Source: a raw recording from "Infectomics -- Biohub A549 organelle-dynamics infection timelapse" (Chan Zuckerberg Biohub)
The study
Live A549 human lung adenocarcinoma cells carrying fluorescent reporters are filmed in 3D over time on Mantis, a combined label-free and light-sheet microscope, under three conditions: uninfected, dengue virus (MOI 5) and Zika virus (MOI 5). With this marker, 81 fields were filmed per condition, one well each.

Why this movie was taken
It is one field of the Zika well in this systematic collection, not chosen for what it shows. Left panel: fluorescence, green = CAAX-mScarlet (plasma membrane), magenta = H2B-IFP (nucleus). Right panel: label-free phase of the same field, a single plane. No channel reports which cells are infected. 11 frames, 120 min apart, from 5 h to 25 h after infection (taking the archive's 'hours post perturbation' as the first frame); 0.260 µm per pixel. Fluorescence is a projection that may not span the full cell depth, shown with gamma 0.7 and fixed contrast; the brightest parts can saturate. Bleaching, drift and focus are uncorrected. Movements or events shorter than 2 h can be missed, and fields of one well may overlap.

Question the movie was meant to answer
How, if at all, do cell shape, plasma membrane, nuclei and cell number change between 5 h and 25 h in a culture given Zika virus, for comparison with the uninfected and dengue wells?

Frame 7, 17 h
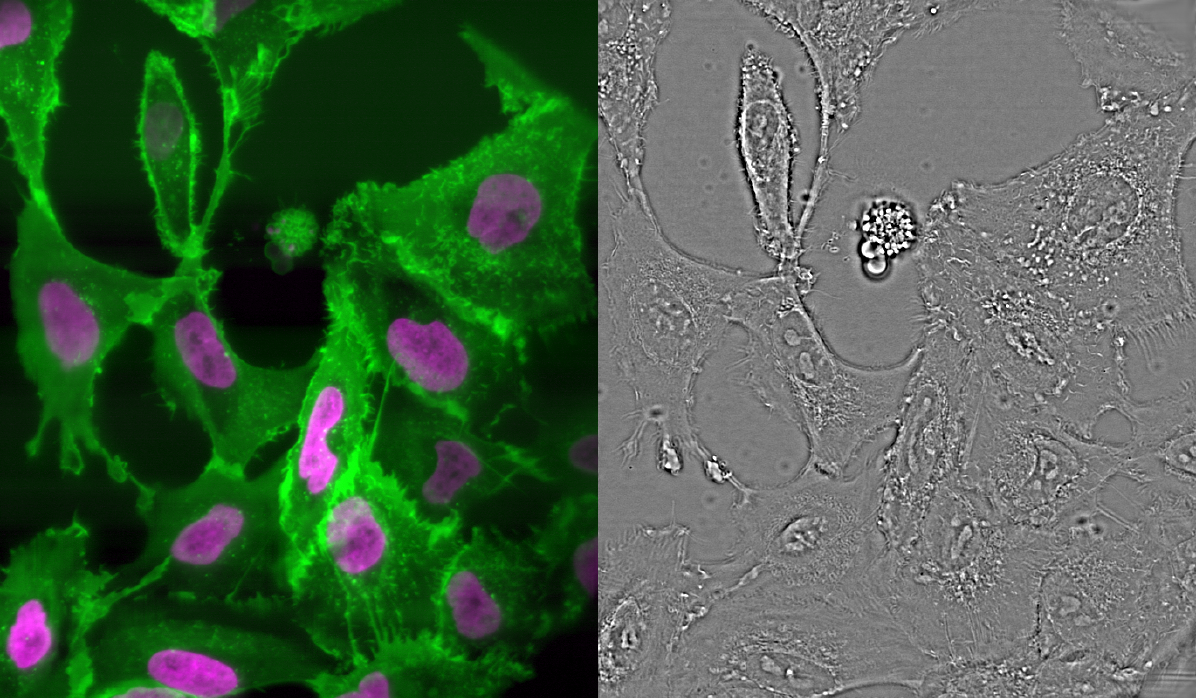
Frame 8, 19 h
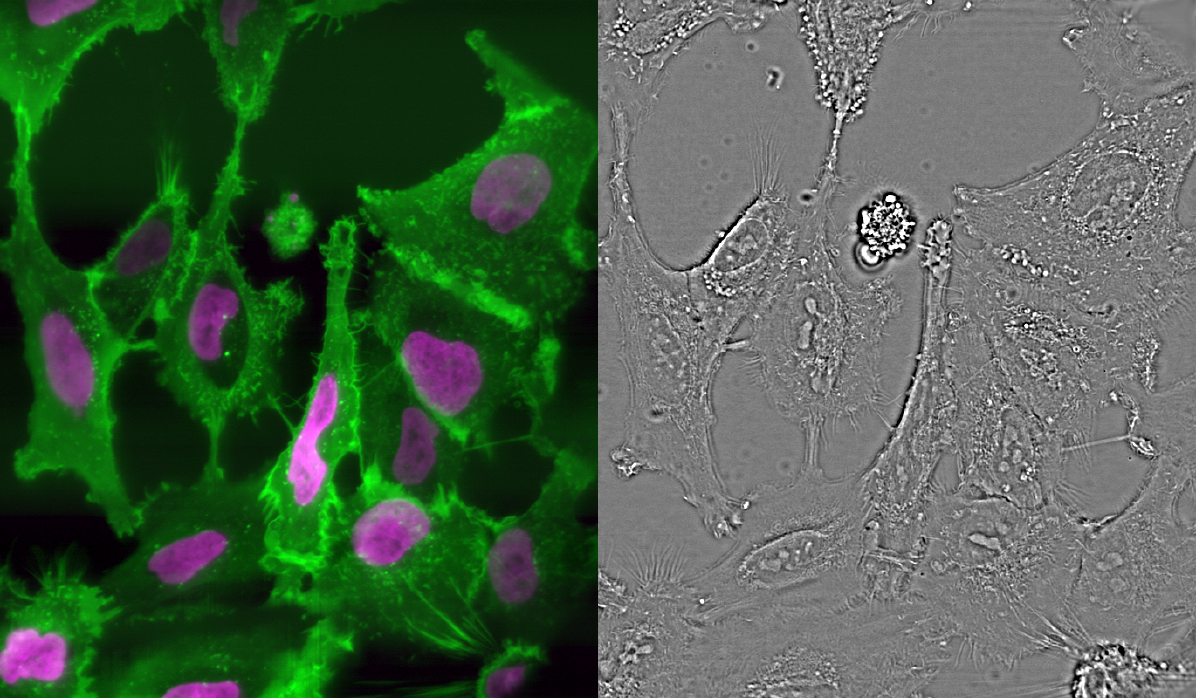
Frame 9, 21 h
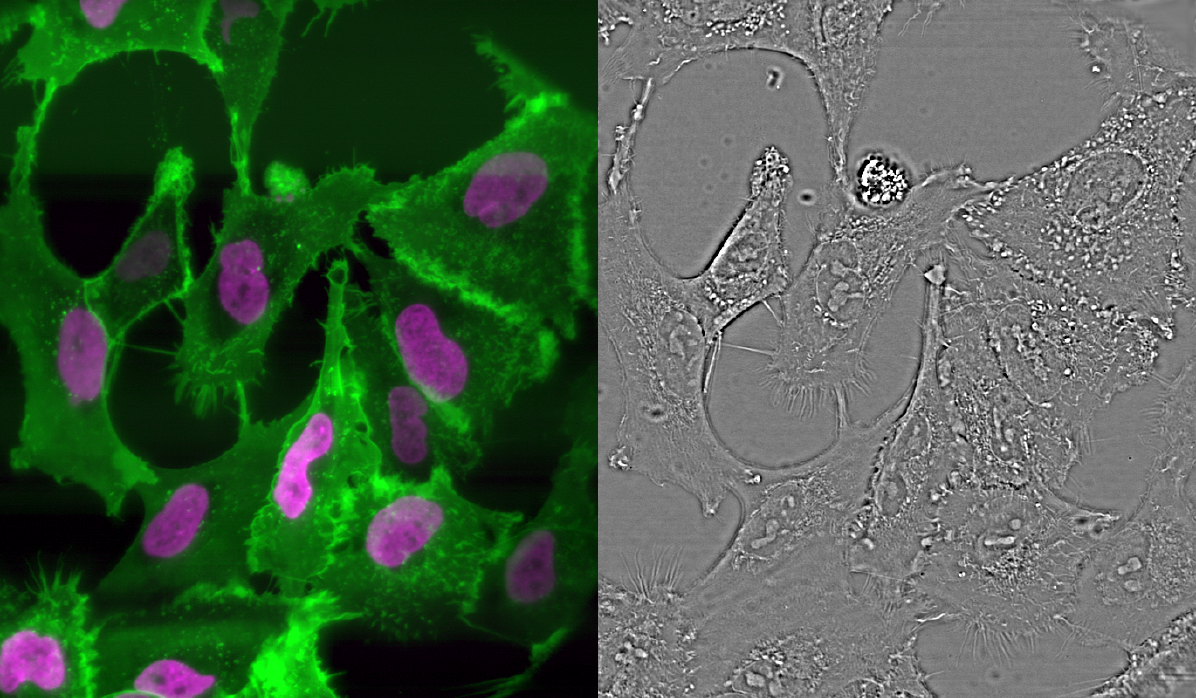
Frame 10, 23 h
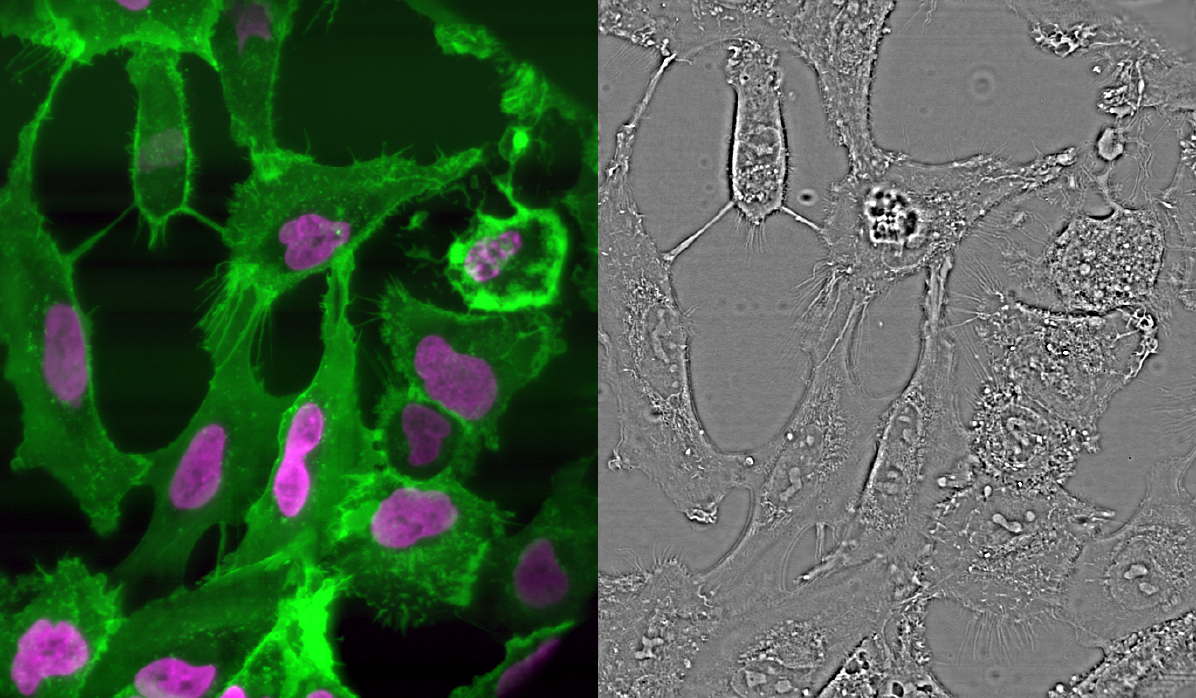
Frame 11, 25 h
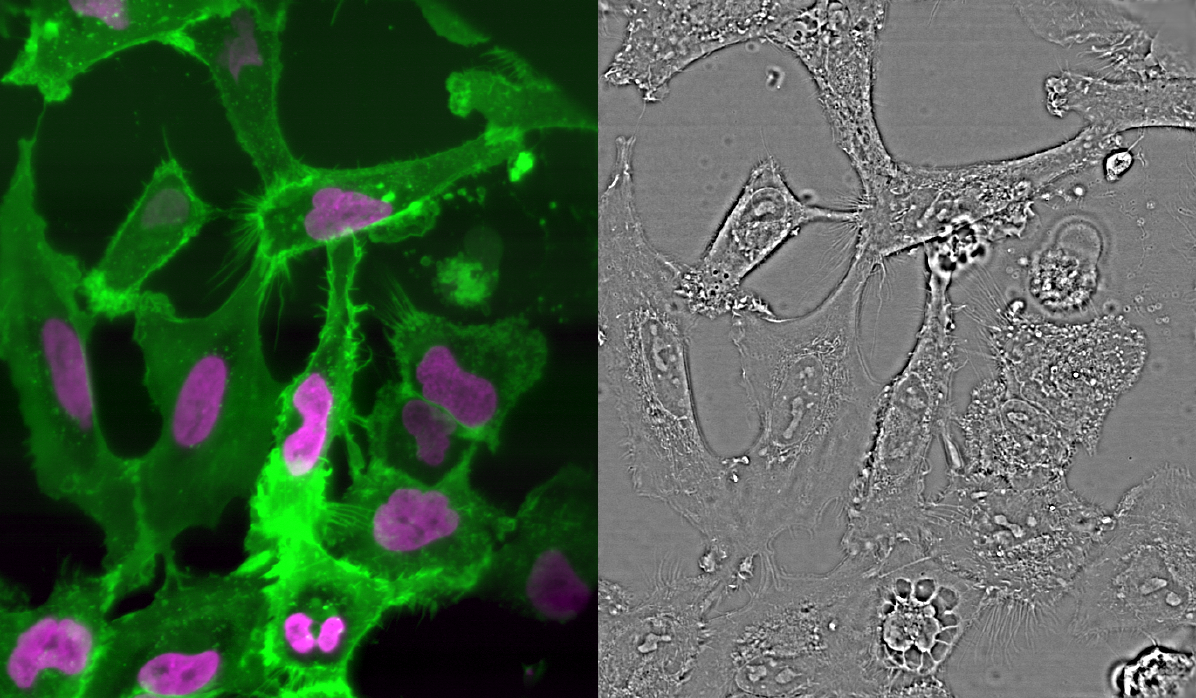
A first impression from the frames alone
Large sharp-edged vacuoles form a rosette around two compact, bright H2B lobes in a cell whose labelled edges still look spread. Seen: at 23 h a cell entering at the bottom holds several sharply bounded vacuoles. At 25 h, probably the same cell has a ring of phase bubbles around two touching, compact H2B lobes, within CAAX-labelled spread edges. Known: Zika can cause ER-derived vacuolation. Inference: this morphology differs from the granular, shrunken corpses, so the field may contain two damage routes, one with large vacuoles before detachment and one with fine vesicles followed by collapse. The paired lobes could be a nucleus squeezed by vacuoles, early chromatin fragmentation or an abnormal mitotic exit. Infection is not reported.

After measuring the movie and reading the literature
Big vacuoles ring the nucleus in Zika-exposed cells
Late in a lung-cell culture given Zika virus, two still-spread cells, in two of three fields looked at, had large clear compartments packed around the nucleus, a change already known from other Zika-infected cell types and not seen in two uninfected fields.

A cell at the bottom of this Zika-given field is, at 25 h, ringed by large clear compartments about 4-5 µm wide. They sit against a compact, two-lobed nucleus, and the membrane label still shows a spread outline. The observation holds. The lobes coincide with two phase-outlined nuclear halves and are joined by H2B signal in the projection. At 23 h vacuoles flank a nuclear cap at the frame edge, and a neighbour is vacuolated as well. That the first is the same cell is inference.

What cannot be tested comes next: infection, vacuole membrane, depth and death have no label here. The fluorescence is a projection and the phase a single plane, so wall and membrane signal need not be at the same depth. The projection could make overlapping cells look like one, and could fill a gap between two lobes. It could not create the phase compartments, which are in a single plane, unsaturated in shape and present over several frames in another cell.

That cell is in Zika field B_4_007003: granules only at 19 h, 8-10 perinuclear pockets at 21 h, fewer and larger ones at 23-25 h. Its chromatin does not become bright, so vacuolation does not require condensation. Clear large-pocket rosettes number 2 cells, in 2 of 3 Zika fields, 0 of 2 uninfected and 0 of 1 dengue; the dengue field has one cell with small vacuoles. Small dark vesicles also occur in uninfected cells. With one well per condition and unblinded scoring, this contrast is weak.

Measurements against my first reading: the 007003 nucleus shrank to 0.88, but 6 of 10 matched nuclei in that field shrank by 10% or more, so squeezing is unsupported. The rosette's walls carry 1.07-1.48 times the CAAX of the lumens, which could mean plasma-membrane-derived vacuoles or a background gradient; the 007003 walls show about none (0.98-1.14). The automatic detector failed on the known case.

The likeliest explanation remains the Zika vacuolation already described, ER-derived and paraptosis-like (review PMC6971992; myoblasts; neural progenitors). Macropinosomes and virus-independent stress remain serious rivals. For A549 and Zika, the paper I opened reports rounding and impedance loss from about 24 h, and a text search in it returned nothing on vacuoles.

The first reader's two routes are supported as two appearances only. No vacuolated cell was followed to death, so they may be stages of one process. The record mentions none of this. What is left as new is a live instance in A549 with unverified infection.

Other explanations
1. Macropinosomes/endosomes (methuosis-like), 30%. For: large clear compartments; A549 makes such vacuoles with jaspine B (PMC9267113, abstract); the rosette walls have a CAAX excess in 7 of 7 boxes (1.07-1.48). Against: in the 007003 cell the ratio is 0.98-1.14 and averages 0.96-1.09 over shifts. The rosette's excess rises toward one side, so a background gradient may cause it. Projection and phase plane differ, so neither result settles it.
2. Surface blebs or gaps between retracting cells, 10%. Against: pockets within a spread outline with membrane signal over them; real gaps in the uninfected field show as dark CAAX holes with bright nets (hole minimum 33 against median 99). A 3D stack is the needed test and is not available.
3. Late mitosis, 10%. For: paired, bright, compact lobes. Against: bridge, nuclear-type outlines in phase, flat cell, vacuoles already present at 23 h beside an ordinary-looking cap, if that is the same cell. Clipping and the 2 h step prevent exclusion.
4. One cell engulfed in or lying on another, 5-10%. For: dim oval. Against: no second nucleus.
5. Virus-independent stress (light, culture, reporter), 30-35%. For: few fields, one well per condition, no infection marker, and small dark vesicles occur in some uninfected cells too (frame 1). Against: no large pockets in 2 uninfected fields.
6. Early apoptosis: compact bright chromatin fits the rosette and is not excluded; the 007003 cell is vacuolated without bright condensation.

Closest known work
Nearest opened: PMC6971992, a review: time-lapse and electron microscopy showed extensive ER-derived vacuoles in ZIKV-infected cells, ending in paraptosis-like death. Same phenotype class; the vacuole passages do not concern A549. What is left as new is only an apparent instance in A549 with a 2 h time course, infection unverified.
Its primary source, Monel et al. 2017, PMC5470047: tried, not openable. Cells as quoted in PMC9555206: HeLa, skin fibroblasts, astrocytes.
PMC7508361 (opened): human myoblasts, caspase-independent, vacuolation with nuclear alterations at 48 h. Same: vacuoles plus nuclear change. Differs: cell type, time, EM.
PMC9555206 (opened): neural progenitors, ER vacuoles, more at 72 h by EM.
PMC9431523 (opened): A549 with ZIKV MOI 1, rounding and impedance decline from about 24 h. Same cell and virus; searching its text for vacuolation gave no passage.
PMC9267113 (abstract only): jaspine B methuosis in A549; a drug, not a virus.
PMC9640912 (abstract only): dengue live ER reporter.

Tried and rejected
An automatic ring detector failed its positive control, finding dirt and not the known rosette, so comparisons are by eye. Integrated H2B as a mitosis test is inconclusive because of clipping. Nuclear shrinkage as evidence of squeezing failed its control. CAAX on the walls is ambiguous: weak excess in the rosette, about none in the second cell. The horseshoe-nucleus cell in Zika 006004 and the dead cells in uninfected frame 11 are not rosettes. Monel et al. not openable. Not runnable here: 3D stack, ER or fluid tracer, infection stain, blind scoring of 81 fields.

